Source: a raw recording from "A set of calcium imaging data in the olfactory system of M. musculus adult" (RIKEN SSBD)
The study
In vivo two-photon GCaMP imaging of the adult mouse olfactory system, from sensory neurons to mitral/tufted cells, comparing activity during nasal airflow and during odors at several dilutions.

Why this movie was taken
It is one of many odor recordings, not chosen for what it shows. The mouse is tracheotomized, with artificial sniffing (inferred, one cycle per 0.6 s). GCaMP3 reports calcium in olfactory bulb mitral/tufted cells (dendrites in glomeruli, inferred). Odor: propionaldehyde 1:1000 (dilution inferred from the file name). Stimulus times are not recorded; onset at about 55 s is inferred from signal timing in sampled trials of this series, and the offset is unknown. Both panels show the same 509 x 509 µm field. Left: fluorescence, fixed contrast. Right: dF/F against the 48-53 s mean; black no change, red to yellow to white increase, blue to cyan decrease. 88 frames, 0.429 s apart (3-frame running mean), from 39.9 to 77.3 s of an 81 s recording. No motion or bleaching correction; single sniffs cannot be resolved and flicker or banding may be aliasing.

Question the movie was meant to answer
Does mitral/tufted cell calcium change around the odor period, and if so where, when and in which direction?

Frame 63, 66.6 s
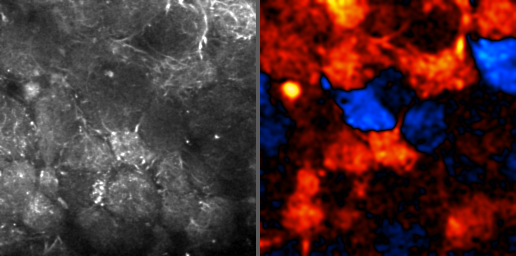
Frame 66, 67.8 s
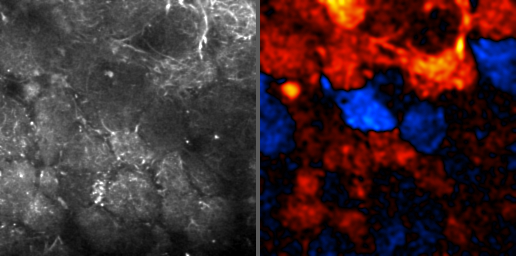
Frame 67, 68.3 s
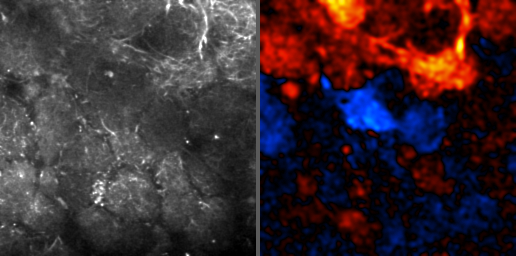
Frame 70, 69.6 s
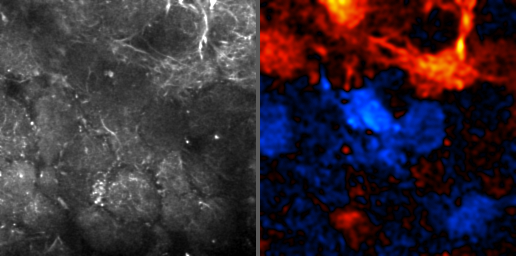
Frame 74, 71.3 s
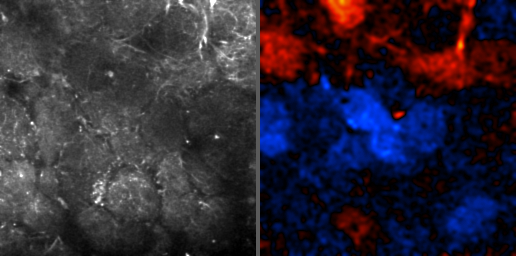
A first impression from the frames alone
The fibrous territory gains calcium as the other odor responses collapse. Seen: between 67.4 and 67.8 s this territory steps up (about 41 to 53% in the earlier note) while the brightest and third central glomeruli and others fall together, and the adjoining corner decrease lifts in the same step. It stays high to 69.6 s. Inference: an odor-off response or release from inhibition is added to a slow on-response in the same output channel. Opposite signs in adjoining territories argue against a focus change.

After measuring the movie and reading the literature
A slow odor response grows when odor ends
In one mouse's smell center, a bundle of nerve fibers already active during an odor became briefly more active as most other responses shut down in both trials examined, but the patch beside it did so clearly in only one.

What cannot be tested comes first: valve times are not recorded, both trials seem to have one duration, and only three-frame means exist. Odor offset is inferred from the collapse of other responses, and no cause can be tested.

Mitral and tufted cells gather their dendrites in glomeruli, and in this field neighbours answer propionaldehyde with very different timing. Some peak at once, some are suppressed, and a fibrous territory at upper right is nearly silent for three to four seconds before climbing to a plateau.

In the main trial it rises again, from about 40% to 56% between 67.4 and 69.1 s, while the brightest spot falls from 120% to below zero and the suppressed corner climbs from -28% to +15%. The step begins from a short dip; it exceeds the earlier plateau peak by only 6 points in the territory, but by 14 in its bundle. Among 267 excited tiles, 26 rise and 175 fall. The rise follows the fibres and survives removal of diffuse light, though in the bundle by only about two plateau standard deviations. Lateral displacement is negligible.

The second trial narrows the claim. The corner reversal is nearly identical and the bundle again exceeds its plateau, 38% against 27%. The body of the territory does not clearly do so, 42% against 41%, and only 8 of 234 tiles rise in both trials. Light from the corner could supply most of the eastern-fibre gain and half of the bundle gain there. The first reader's observation is right for this movie, but only the bundle repeats, in two of two trials.

Release from inhibition fits the early silence, slow growth and extra rise, yet the early dip is small and the suppressed central glomeruli do not rebound at this moment. A rise in sensory input as vapour clears fits about as well: glutamate imaging finds suppression and slow facilitation already present in the input, and many M/T glomeruli respond less as concentration passes an optimum. Opposite signs in neighbours argue against focus change, but do not exclude crosstalk or choose a mechanism.

Offset activity is well known. Mouse M/T glomeruli show inverted post-odor patterns with rebound of suppressed units, much like the corner, and juxtaglomerular OFF cells track stimulus duration. What is left is an increase on top of existing excitation, counted in one bundle and two trials. I did not find that form in the passages read, and the source paper was not readable. Several odor durations with valve times and unaveraged traces would test the offset link; paired glutamate imaging would separate input from disinhibition. I score it as a modest new case of a known kind.

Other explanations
1) Sensory input rises at offset (non-monotonic concentration response, receptor unblocking). For: PMC8059884 finds input and M/T calcium usually share dynamics. Against: nothing in this movie. About 35%. 2) Optical crosstalk from the rebounding corner. For: gain climbs toward the corner; scaling each region's early dip to the corner predicts 2.9 of 3.6 units in eastern fibres and 4.4 of 8.7 in the bundle in trial 1. Against: predicts 1.9 of 8.3 and 3.5 of 12.3 in trial 3, none in western fibres; the scaling may underestimate if an early excitation masked the dip; high-pass contrast still rises. Contributes; sole cause about 15%. 3) Plateau ripple, possibly aliased sniffing: per-frame plateau swings are 4-8 units and the pre-step dip inflates the jump. Likely enough for the western and middle fibres in trial 1; about 10% for trial 3. 4) Displacement or focus: lateral shift about 0.05 px, neighbours of different sign; axial shift not measured directly. Under 5%. 5) Continuation of the slow ramp: it had flattened by about 63-65 s. About 5%. 6) Averaging: the 3-frame mean blurs timing by about 0.4 s and can alias sniffs, but cannot by itself create an overshoot above the values averaged. Causes overlap, so these do not sum to one.

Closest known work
Nearest: PMC13066794 (opened in passages): mouse M/T glomerular dendrites, awake, GCaMP6f, 5 s odors; ON and OFF population patterns anticorrelate, and rebound excitation of glomeruli suppressed during odor is named. Same: glomerular M/T offset activity and inversion, matching our corner. Left as new: a rise on top of an existing excitation, in 2 trials of one field. PMC3578271 (opened in passages): juxtaglomerular OFF cells whose latency tracks stimulus duration; different cell type, pure OFF. PMC8059884 (opened in passages): slow facilitating and suppressive glutamate input onto M/T cells, with correlated calcium; no offset increment found in the passages read. PMC11908152 (opened in passages): M/T glomeruli with increasing-then-decreasing concentration responses; offers a mechanism, not an offset test. PMC3610170 (abstract only): anesthetized M/T dynamics relatively simple.

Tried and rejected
Lateral displacement (phase correlation, whole field and upper right): rejected. Diffuse glow as whole explanation: rejected for trial 3, not for eastern fibres in trial 1 and it may supply half of the bundle step there. Saturation: rejected as a source. General brightening: rejected, 175 of 267 excited tiles fall by more than 5 points. Regular repeat of the whole territory: rejected by trial 1, where western and middle fibres do not exceed the plateau peak. Top-middle territory as a second example: rises slightly in trial 3 but falls in trial 1. Suppressed central glomeruli do not rebound at this moment, so release is not general.

